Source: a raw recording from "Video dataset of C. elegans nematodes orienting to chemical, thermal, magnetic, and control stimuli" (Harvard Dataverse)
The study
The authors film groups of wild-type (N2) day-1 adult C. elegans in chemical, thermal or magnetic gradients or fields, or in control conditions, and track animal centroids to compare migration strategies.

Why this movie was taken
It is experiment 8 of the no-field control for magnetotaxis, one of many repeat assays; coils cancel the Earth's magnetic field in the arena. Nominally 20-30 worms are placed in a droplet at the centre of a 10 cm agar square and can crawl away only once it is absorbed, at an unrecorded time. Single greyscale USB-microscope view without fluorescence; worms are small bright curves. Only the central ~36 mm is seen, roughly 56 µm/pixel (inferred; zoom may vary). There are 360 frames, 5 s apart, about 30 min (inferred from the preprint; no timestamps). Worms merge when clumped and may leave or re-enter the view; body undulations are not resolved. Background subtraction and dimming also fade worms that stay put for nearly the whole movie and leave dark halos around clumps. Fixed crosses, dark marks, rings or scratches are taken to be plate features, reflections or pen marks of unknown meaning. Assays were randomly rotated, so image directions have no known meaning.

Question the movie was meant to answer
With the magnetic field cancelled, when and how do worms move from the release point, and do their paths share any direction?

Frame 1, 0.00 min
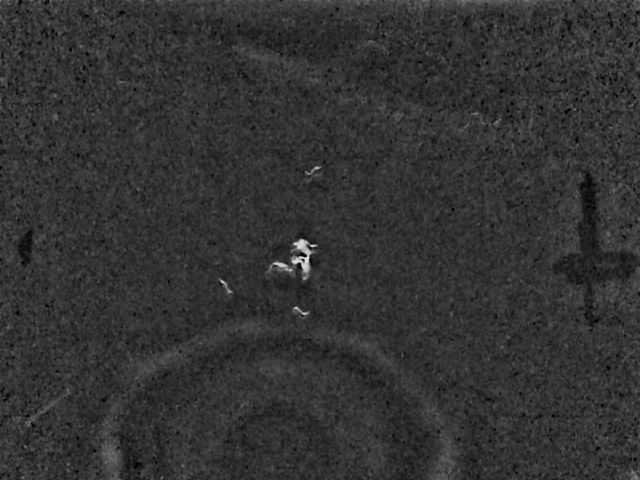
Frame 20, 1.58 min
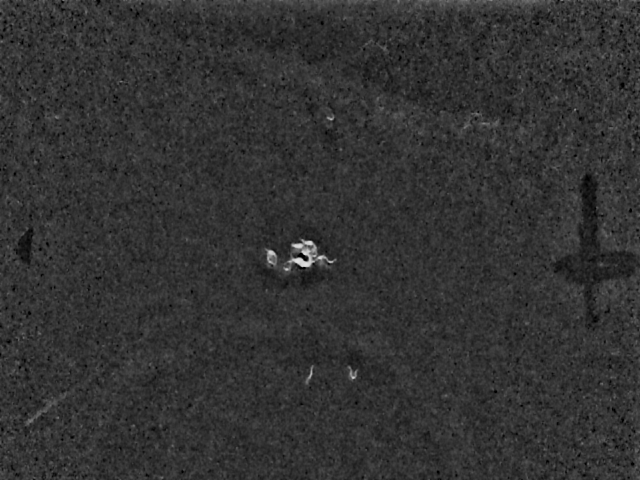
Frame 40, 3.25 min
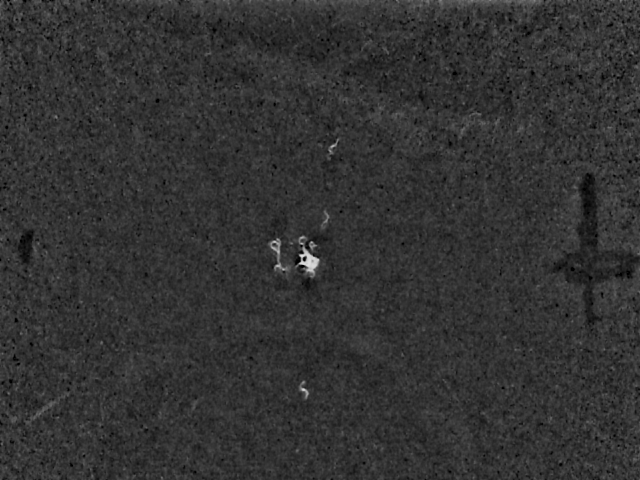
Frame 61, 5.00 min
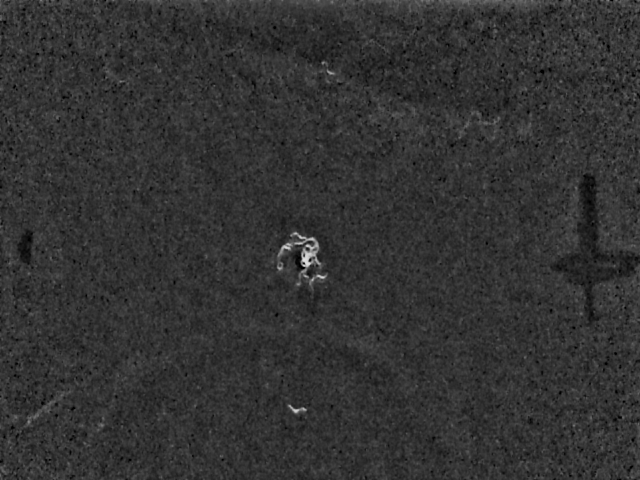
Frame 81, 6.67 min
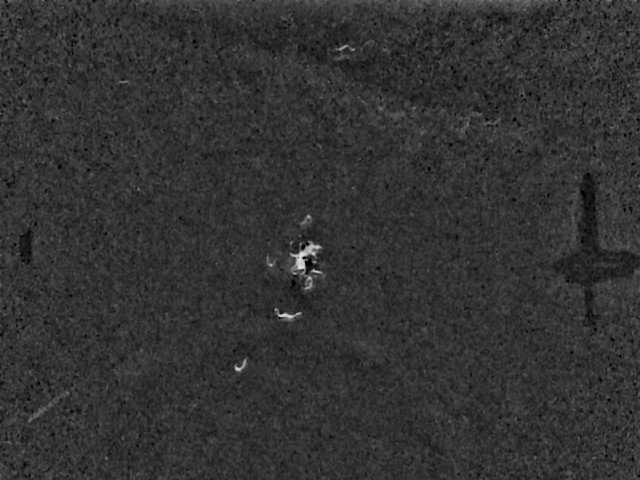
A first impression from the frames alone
Worms return to the core often, some by fast, fairly direct runs. Seen: returns merge with the core near 0.5, 7.67, 9.1, 10.8, 24.2, 25.2 and 28.84 min. The last worm reverses from about 6 mm and comes back at nearly 0.2 mm/s. Inference: from 6 mm, a core of roughly 1.2 mm radius is a small target for a randomly chosen straight heading, so direct returns hint at attraction or at backtracking along the outward path. Counterevidence: one worm passed about 3 mm from the core's centre near 27.3 min and veered around it, and local search naturally revisits its origin. Pheromone attraction is established in other assays but was not tested here.

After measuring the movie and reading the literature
Worms rejoin the crowd about as chance predicts
Three of nine trips that took worms more than 5 mm from the release crowd ended back in it, about what turning with no sense of the crowd's position would give, so these few returns are no evidence of attraction or homing, though they are too few to exclude a weak pull.

What could not be tested comes first: whether worms come back to a worm-free wet spot, or to worms that make no pheromone. Without that, this report can only ask whether the returns in one movie exceed chance. With nine excursions that is a weak test; a moderate pull would pass it.

In this control assay most worms stay in a crawling clump for the half hour, with two to four out on the agar. Some return. All seven listed merges are visible in single frames, and two more were missed. One worm reached 6.2 mm, turned, and covered 3.7 mm toward the clump in 20 s, about 0.19 mm/s on the inferred scale. Of nine excursions beyond 5 mm, three returned, or two if two worms that touched swapped identity.

A single random heading from 6 mm would hit the clump about one time in ten. But about a third of 10-second steps here involve a turn sharper than 90 degrees, so a lingering worm redraws its heading many times. Walks rebuilt from the movie's own steps, with turn side randomised, return in about a third of cases, and 8-16% of those cover the last 5 mm in 20 s or less. Three of nine is what that predicts.

Direct signs of guidance are absent or ambiguous. Turns did not favour the clump's side (index -0.002, CI -0.059 to 0.054). Sharp turns near the clump were equally likely heading away and toward with 10 s steps, but commoner heading away with 15 s steps (0.46 against 0.33, untested). Of 25 fast runs, two aimed at the clump and eight away. Three returns mostly followed the outbound path within about a body length, as after a reversal or U-turn; one came by a different, slow route.

Returns from beyond 5 mm are seen in two of five other movies, including a straight out-and-back to 9.4 mm in NOFIELD_7, whose chance probability I did not compute. Across those five movies automatic tracks give 5 returns in 65 excursions, below the simulated 0.19-0.29. Lost tracks and directed dispersal may explain that. It shows the null is approximate, and it does not point to attraction.

Seen: the returns, their speeds and paths. Inferred: ordinary local search revisiting its start. Untested: the cause. Early off-food movement of this kind is already described, and attraction by indole ascarosides is real in other assays. The preprint could not be read.

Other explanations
(a) Ordinary backtracking after a reversal or omega turn, blind to the core; about 50% as the manoeuvre in the short returns, and compatible with the main explanation. For: f56 stays within about 0.2 mm of its outbound path over its first five points, then 1.1 mm; f344 within 0.1-0.8 mm; f128 within 0.8 mm except a last point at 1.2 mm; the NOFIELD_7 worm comes back by the corridor it left by. Against: f160 is 0.5-7 mm from its outbound path, and f344 drifts off progressively. Reversal and turn cannot be told apart at 5 s.
(b) Attraction to other worms, residual liquid or odour at the core; about 17%. For: indole ascarosides attract N2 hermaphrodites (PMC3254649); NOFIELD_9 keeps a second small cluster; the 15 s turn-rate difference; NOFIELD_9 steering 0.029, CI touching zero. Against: steering near zero in this movie; NOFIELD_9 turn rate differs the wrong way (-0.10, CI -0.18 to -0.02); few returns in the other movies. Untested causally.
(c) Path-integration homing; about 1-2%. The straight NOFIELD_7 return is the only hint, and a reversal or U-turn explains it as well; f160 is slow and curved.
(d) Tracking artefact; about 3% for the returns as a whole, since merges are visible in single frames, but identity is really uncertain for f160.

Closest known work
Nearest opened: PMC3818405 (passages). Single day-1 adults off food on large plates; it cites earlier work that early motion off food has features of a random walk, and its mirror model flips turns at random, like the null here. About 30% of its tracks are more directed than that null, which may be why the null over-predicts returns in the other movies here. One worm per plate, so no crowd to rejoin.
PMC12310198 (opened, passages): local search with many reorientations that fall over time off food; no crowd and no return rates in the passages read.
PMC3254649 (opened, passages): indole ascarosides attract and aggregate N2 hermaphrodites; applied compounds, not return paths to a release clump.
PMC4798983 and PMC5662291: abstracts only; random search and diffusive isotropic navigation.
Left as new: only the return counts for this assay, which need no new mechanism.

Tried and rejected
First tracker, with a small linking distance, broke fast worms into pieces and kept ring artefacts; replaced.
Automatic counting first missed the f344 return because the track stopped at the 2.4 mm cut; restored from single frames.
My first hand ledger of eight missed the f13-14 exit; corrected to nine. A check printed nothing and was rerun as 40 and 41.
NOFIELD_9's emptied spot as a worm-free target: spoiled by the second cluster beside it. LINMTX_7's counted return could not be followed by eye.
The 10% single-heading argument (a 1.9 mm target seen from 6 mm; arithmetic) was rejected as the null: a worm turning sharply on about a third of 10 s steps gets many draws before leaving.

